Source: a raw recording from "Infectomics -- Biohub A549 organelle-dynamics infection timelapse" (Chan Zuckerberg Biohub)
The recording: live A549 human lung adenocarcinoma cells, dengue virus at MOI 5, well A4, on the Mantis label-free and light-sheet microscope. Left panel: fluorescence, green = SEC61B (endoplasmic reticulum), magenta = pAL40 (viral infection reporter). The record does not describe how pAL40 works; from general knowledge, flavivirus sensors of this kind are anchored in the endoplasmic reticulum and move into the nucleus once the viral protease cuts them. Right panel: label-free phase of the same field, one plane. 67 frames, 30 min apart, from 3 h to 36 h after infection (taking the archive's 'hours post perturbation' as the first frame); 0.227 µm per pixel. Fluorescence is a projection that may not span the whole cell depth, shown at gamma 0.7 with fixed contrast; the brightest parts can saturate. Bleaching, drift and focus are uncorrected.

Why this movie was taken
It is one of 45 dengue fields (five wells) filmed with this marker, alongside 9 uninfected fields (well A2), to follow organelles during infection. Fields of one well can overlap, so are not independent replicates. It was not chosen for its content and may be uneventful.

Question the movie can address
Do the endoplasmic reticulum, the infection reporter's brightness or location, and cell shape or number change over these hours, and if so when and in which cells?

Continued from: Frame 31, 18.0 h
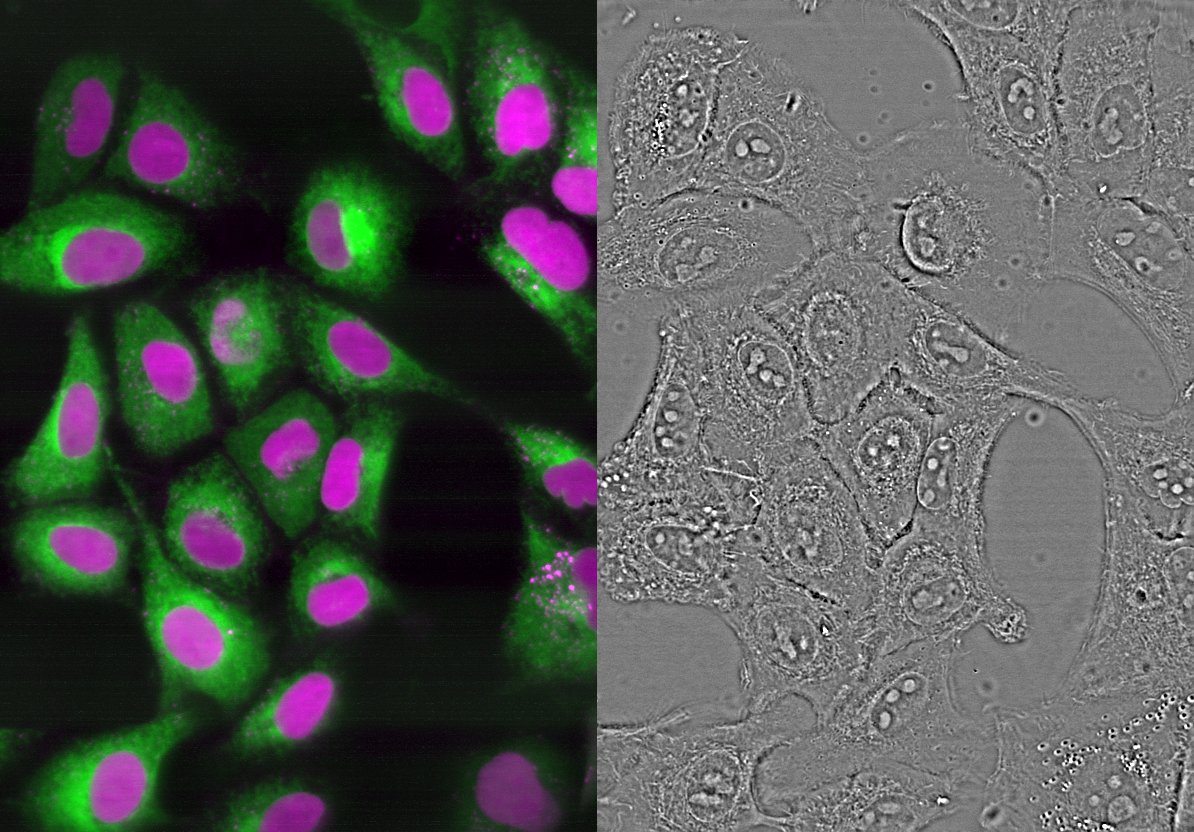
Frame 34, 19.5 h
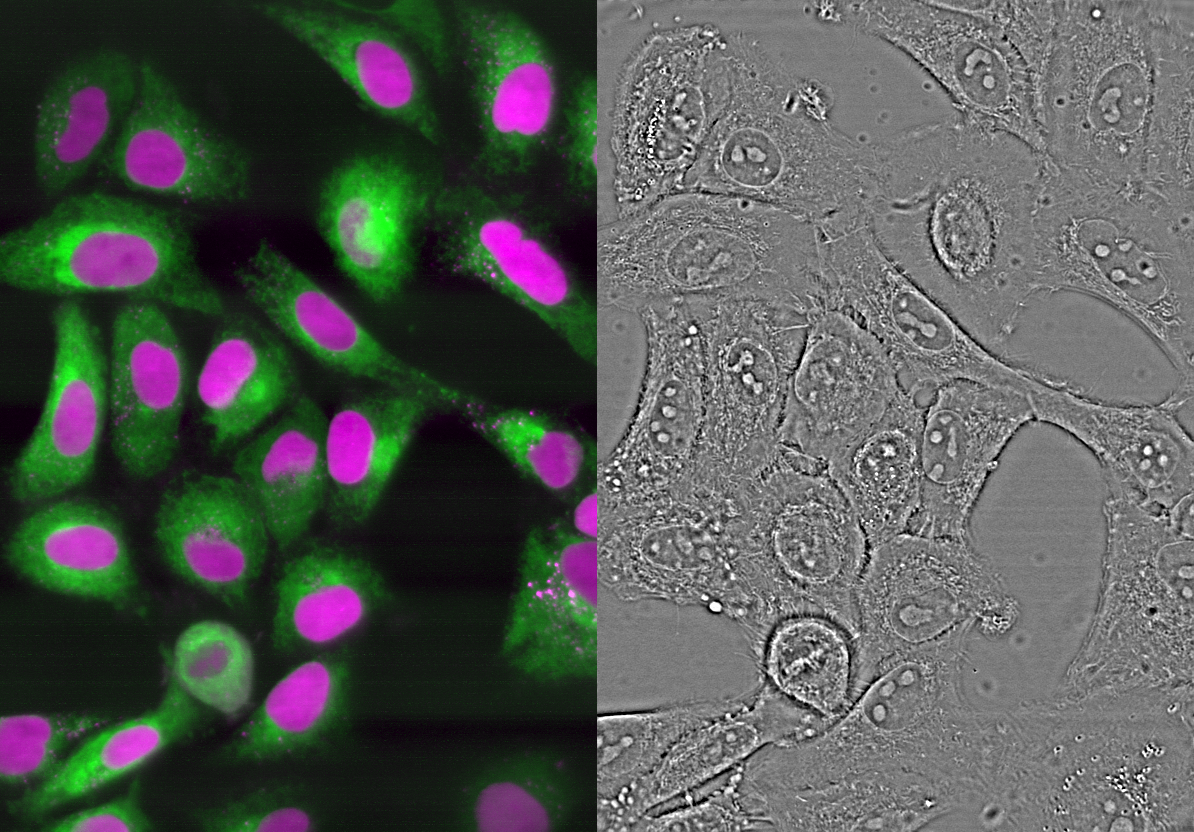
Reporter-positive cells still enter and complete mitosis, so whatever pAL40 reports has not arrested their cycle. The SEC61B-rich cell at the lower edge rounds by 18.5 h, and its nuclear pAL40 disperses through the cell, as expected once the envelope opens. At 19 h it is two violently blebbing bodies, which could pass for apoptosis. By 19.5 h, however, two daughters have respread with smooth, reporter-filled nuclei, so this was blebbing cytokinesis, probably cortical contractility during division, followed by rapid reimport.

Its neighbour withdraws its long process after 19 h and by 19.5 h is round with dispersed pAL40. Phase shows a bar across it, probably a metaphase plate.

The cell that had seemed to lose nuclear pAL40 regains a bright nucleus from 18.5 h while SEC61B gathers beside it. That supports shifting overlap rather than reporter export. The upper cell's ER cap now spreads across its crescent nucleus, dimming pAL40 there, probably by the same overlap. I see no death.

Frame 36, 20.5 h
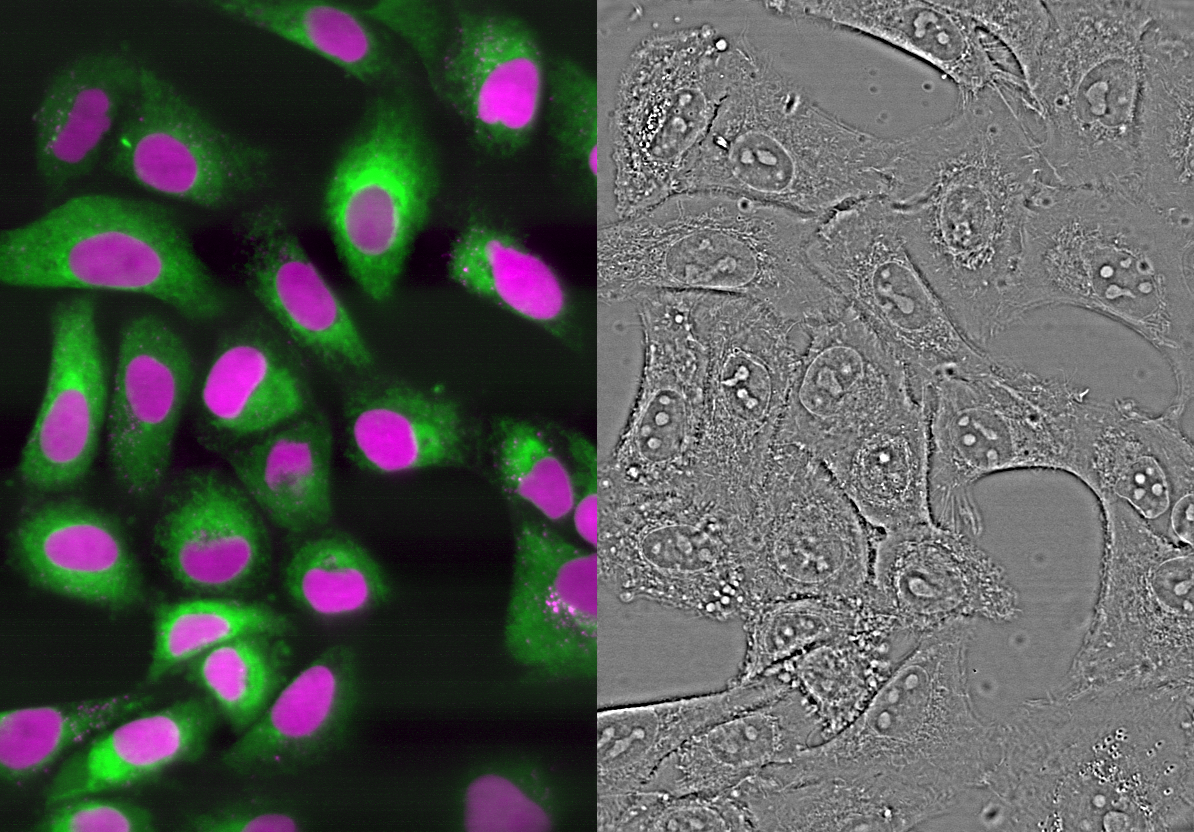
The metaphase cell finishes division, so a second reporter-positive cell has passed through mitosis. By 20 h it is two daughters, each with SEC61B-rich cytoplasm and a pAL40-filled nucleus, and by 20.5 h they have spread further. Refilling within 30 min of metaphase fits rapid import of reporter already freed, without requiring new cleavage.

The upper cell's ER cap was reversible. SEC61B slides off the nucleus from 20 h and by 20.5 h forms a broad perinuclear band as the cell elongates, while the nucleus becomes a full oval and regains pAL40. This weakens my idea of a lasting, dengue-driven accumulation and favours membrane stacked by cell compaction. In the cell bearing the knob, the nucleus instead becomes kidney-shaped around adjacent ER, while the knob spreads into a ruffled margin by 20.5 h, which favours actin-driven protrusion.

The elongated cell withdraws its long, ER-containing process, while the neighbour below spreads into the gap. I see no death.

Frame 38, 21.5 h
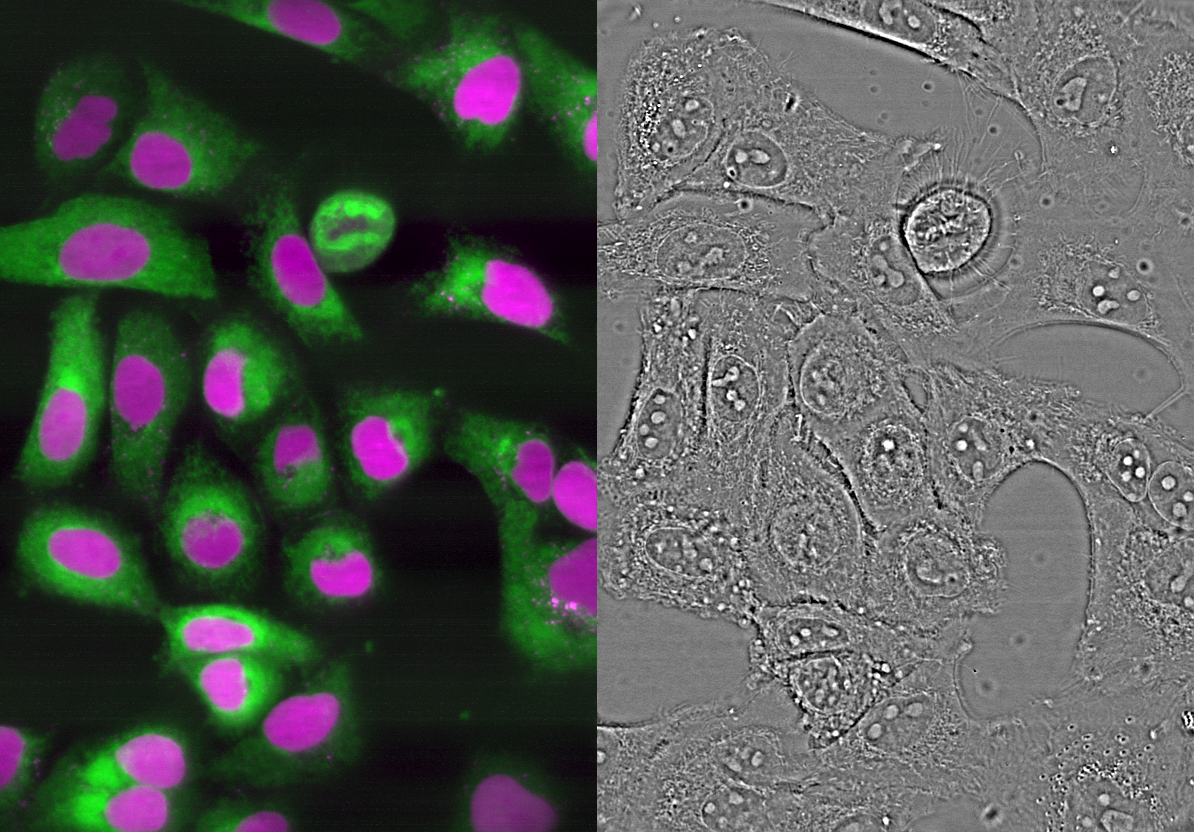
The upper SEC61B-rich cell, whose juxtanuclear cap came and went, enters mitosis, so a cell with that ER behaviour and a positive reporter can still pass the G2 checkpoint. At 21 h its pAL40 fades from the nucleus and spreads into the cytoplasm while SEC61B still rings it, and phase no longer shows clear nucleoli. The nuclear barrier has probably just become leaky, before the surrounding ER disperses. By 21.5 h the cell is round, tethered by fine retraction fibres, with two SEC61B-rich bands flanking a central dark bar, most likely ER kept off a metaphase plate. I see no separation yet. The perinuclear band I attributed at 20.5 h to relief of compaction may instead have been partly premitotic ER reorganisation.

In several interphase neighbours, nuclei indent or appear partly covered beside gathered SEC61B. Across the field SEC61B stays more concentrated in local patches than in uninfected cells, about 1.9 against 1.6 times the surrounding cytoplasm. ER gathering is thus widespread, though its shape and timing differ from cell to cell. Nuclear pAL40 otherwise persists, and I see no death.

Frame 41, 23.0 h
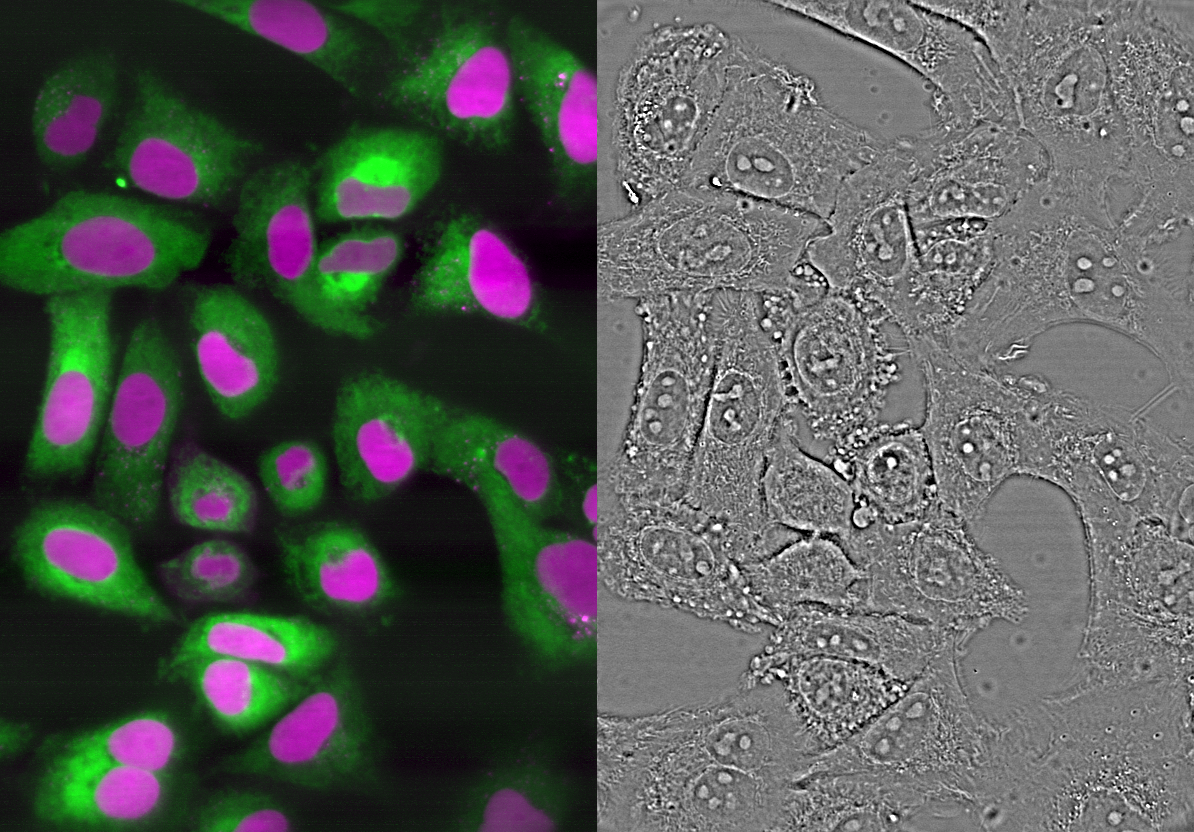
Two more reporter-positive cells complete mitosis, so division continues 23 h into infection. The upper cell cleaves through a blebbing, pinched stage at 22 h. By 22.5 h its daughters have flattened nuclei facing each other, refilling with pAL40 but still dimmer than neighbours. SEC61B concentrates on each nucleus's far side and tightens into a dense cap by 23 h. This matching placement suggests ER gathering around the centrosome inherited from each spindle pole, and supports a cytoskeletal explanation for the mother's cap over a dengue-specific one.

The central lower cell rounds by 22.5 h, with a chromosome plate in phase and pAL40 dispersed to its margin. By 23 h its two daughters have small nuclei that are only partly reloaded.

Beside it, two reporter-positive interphase cells pull back from their neighbours and acquire many rounded marginal blebs from 22.5 h. Their nuclei remain intact, so adhesion loss and cortical contraction are likely; early cytopathic stress is possible, but I see no confirmed death.

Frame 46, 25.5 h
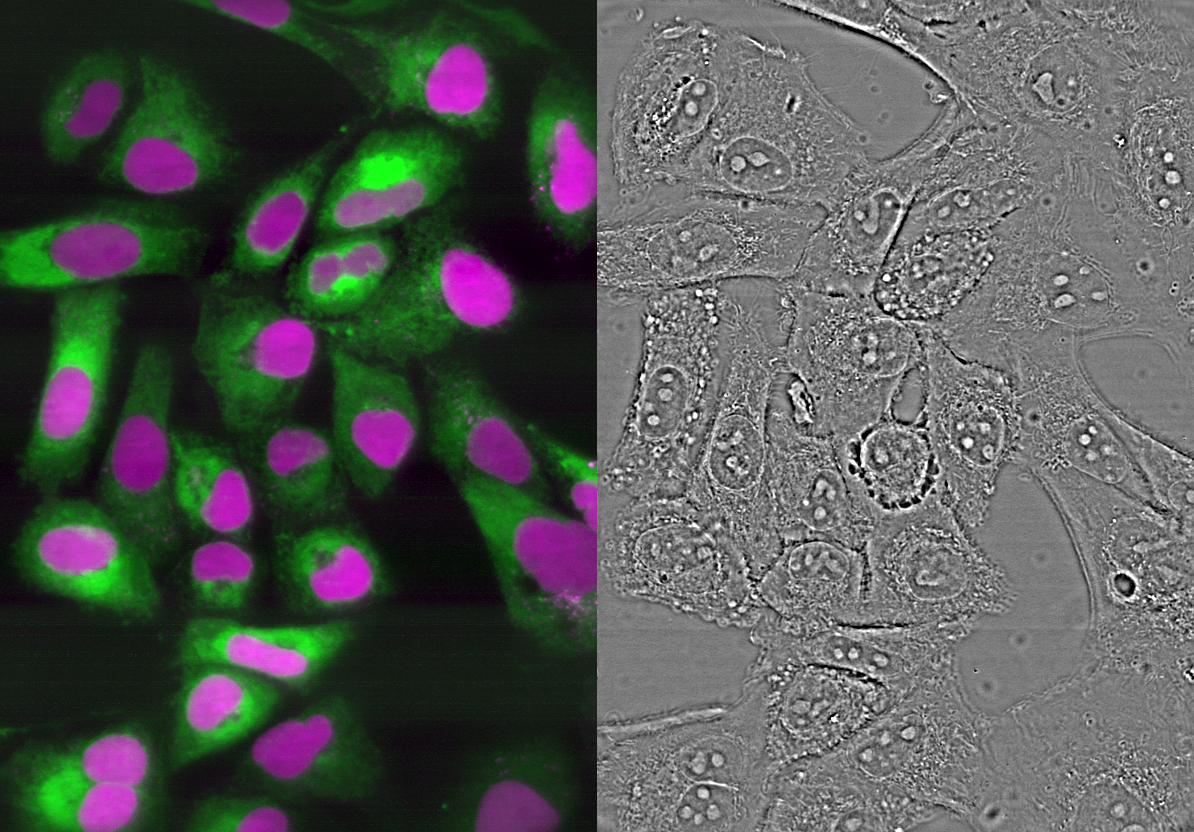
The blebbing reporter-positive cells regain substrate contact, but the smaller one then begins to vacuolate. The larger sheds most of its blebs by 24.5 h and spreads; its kidney-shaped nucleus rounds out by 25.5 h. The smaller flattens at 25 h, and by 25.5 h a ring of dark, rounded compartments lines its margin around an intact nucleus. In phase these look like hollow spaces, unlike the bright surface blebs seen earlier, so they are probably cytoplasmic vacuoles.

The upper daughters keep dense juxtanuclear SEC61B caps for 3 h after division, and their nuclei bend around them; the lower nucleus pinches into two lobes. The lower sister pair reloads pAL40 strongly by 24 h; one of them gathers only a looser, dimmer ER mass beside its nucleus. Uninfected cells also indent their nuclei against juxtanuclear ER, so this arrangement does not need virus. The density and persistence in both daughters may reflect inherited high SEC61B expression, centrosomal organisation or dengue-driven accumulation. Their still-dim pAL40 may reflect low reporter or overlying ER rather than impaired import.

Beside them, a strongly positive cell extends an ER-filled sheet from 25 h. I see no new division or death.

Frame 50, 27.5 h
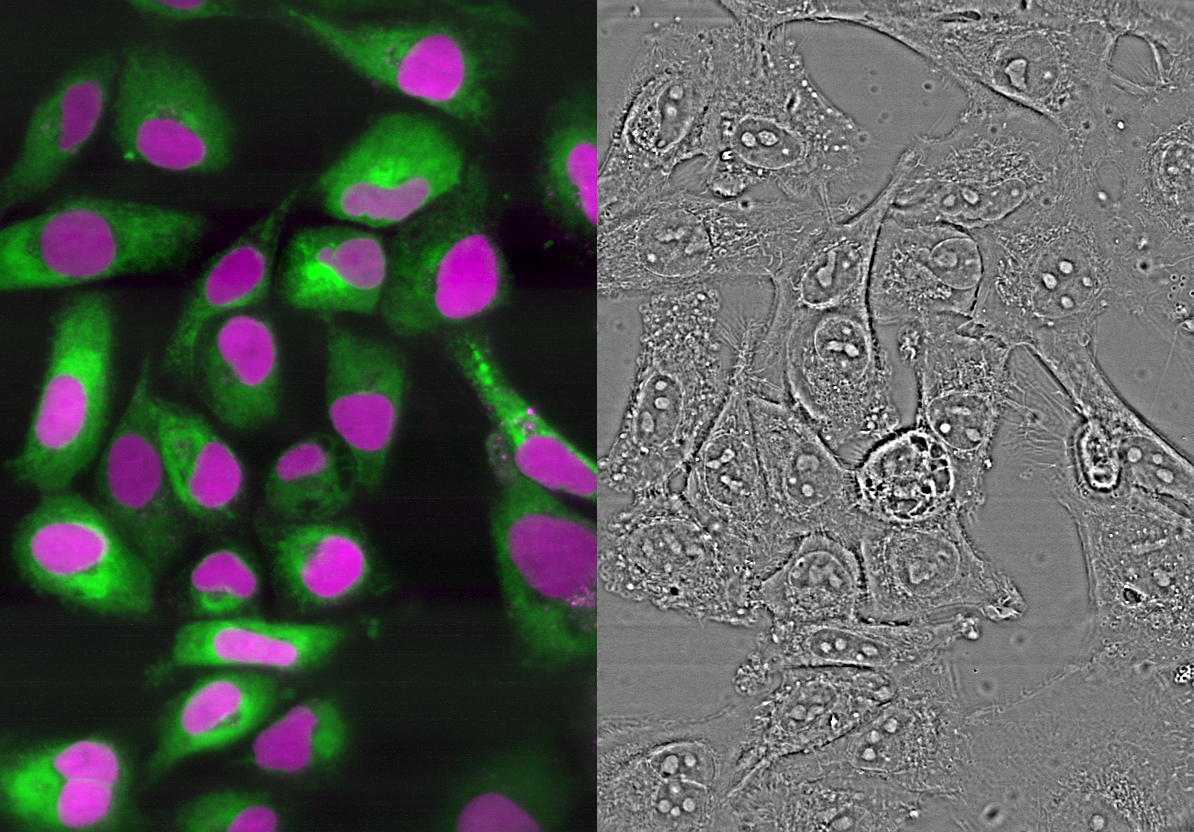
Dengue-exposed cells now show the first probable death. A reporter-positive cell beside the right-hand gap is spread and intact at 26 h, then shrinks abruptly at 26.5 h, leaving retraction fibres. By 27 h it is a compact, refractile oval that has lost most of its SEC61B and nuclear pAL40, and by 27.5 h it is smaller and almost dark. Losing both signals without forming daughters argues against mitosis and suggests lost membrane integrity or protein breakdown; viral cytotoxicity is plausible but unproven.

In the smaller of the two formerly blebbing cells, the ring of rounded compartments swells at 26 h and fills most of the cytoplasm by 27 h. SEC61B lies around dark voids, so these are cytoplasmic vacuoles, of ER or endosomal origin. Its nuclear area shrinks by about a quarter or more and the cell rounds by 27.5 h, suggesting serious stress, but it retains pAL40.

The upper daughter's ER cap largely disperses by 27.5 h, while her sister's spreads beside a still-lobed nucleus. These caps therefore remain dynamic, and most neighbours stay intact.

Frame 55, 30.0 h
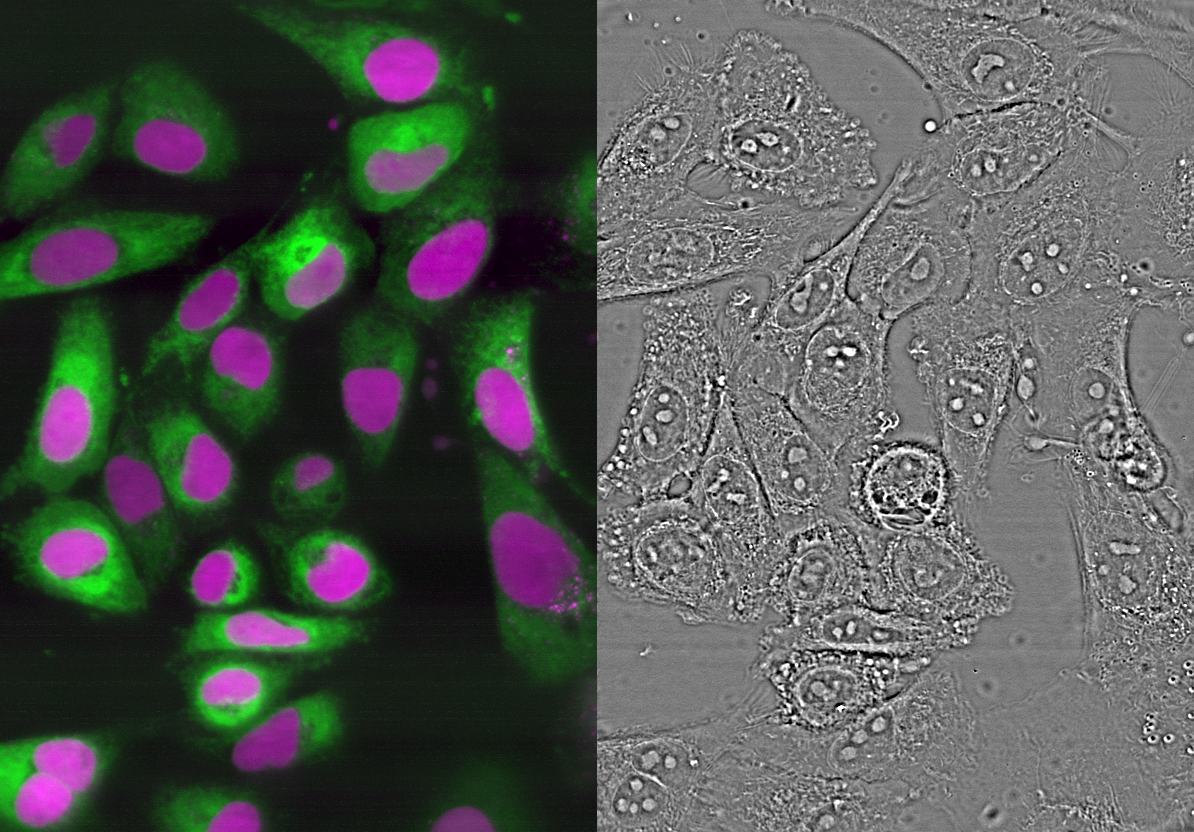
The dead cell now breaks apart, which supports death over mitosis. It is still one compact body on retraction fibres at 28 h. By 28.5 h it is a cluster of refractile vesicles with rounded fragments strung across the gap, some faintly pAL40-positive. Apoptotic fragmentation is likely, although secondary lysis is possible. The remains stay against its positive neighbour, so engulfment is possible but cannot be told from overlap.

The vacuolated cell stays round and stressed. Its many voids give way to a few larger, crescent-shaped ones at the rim, probably by fusion, while SEC61B occupies the cell body between them. From 27.5 to 30 h its nuclear area falls by about a quarter and total nuclear pAL40 by about 40%. Below it, another reporter-positive cell withdraws its tapered process from 29 h and contracts into a blebbed, granular body with an intact nucleus, probably adhesion loss or early stress.

The capped upper daughter's nucleus is deeply lobed at 28.5 h but oval by 29 h, so the lobing was reversible. Her SEC61B cap opens into a ring around a dark core by 29.5 h, perhaps a vacuole or an ER-excluding centrosome–Golgi zone. I see no division.

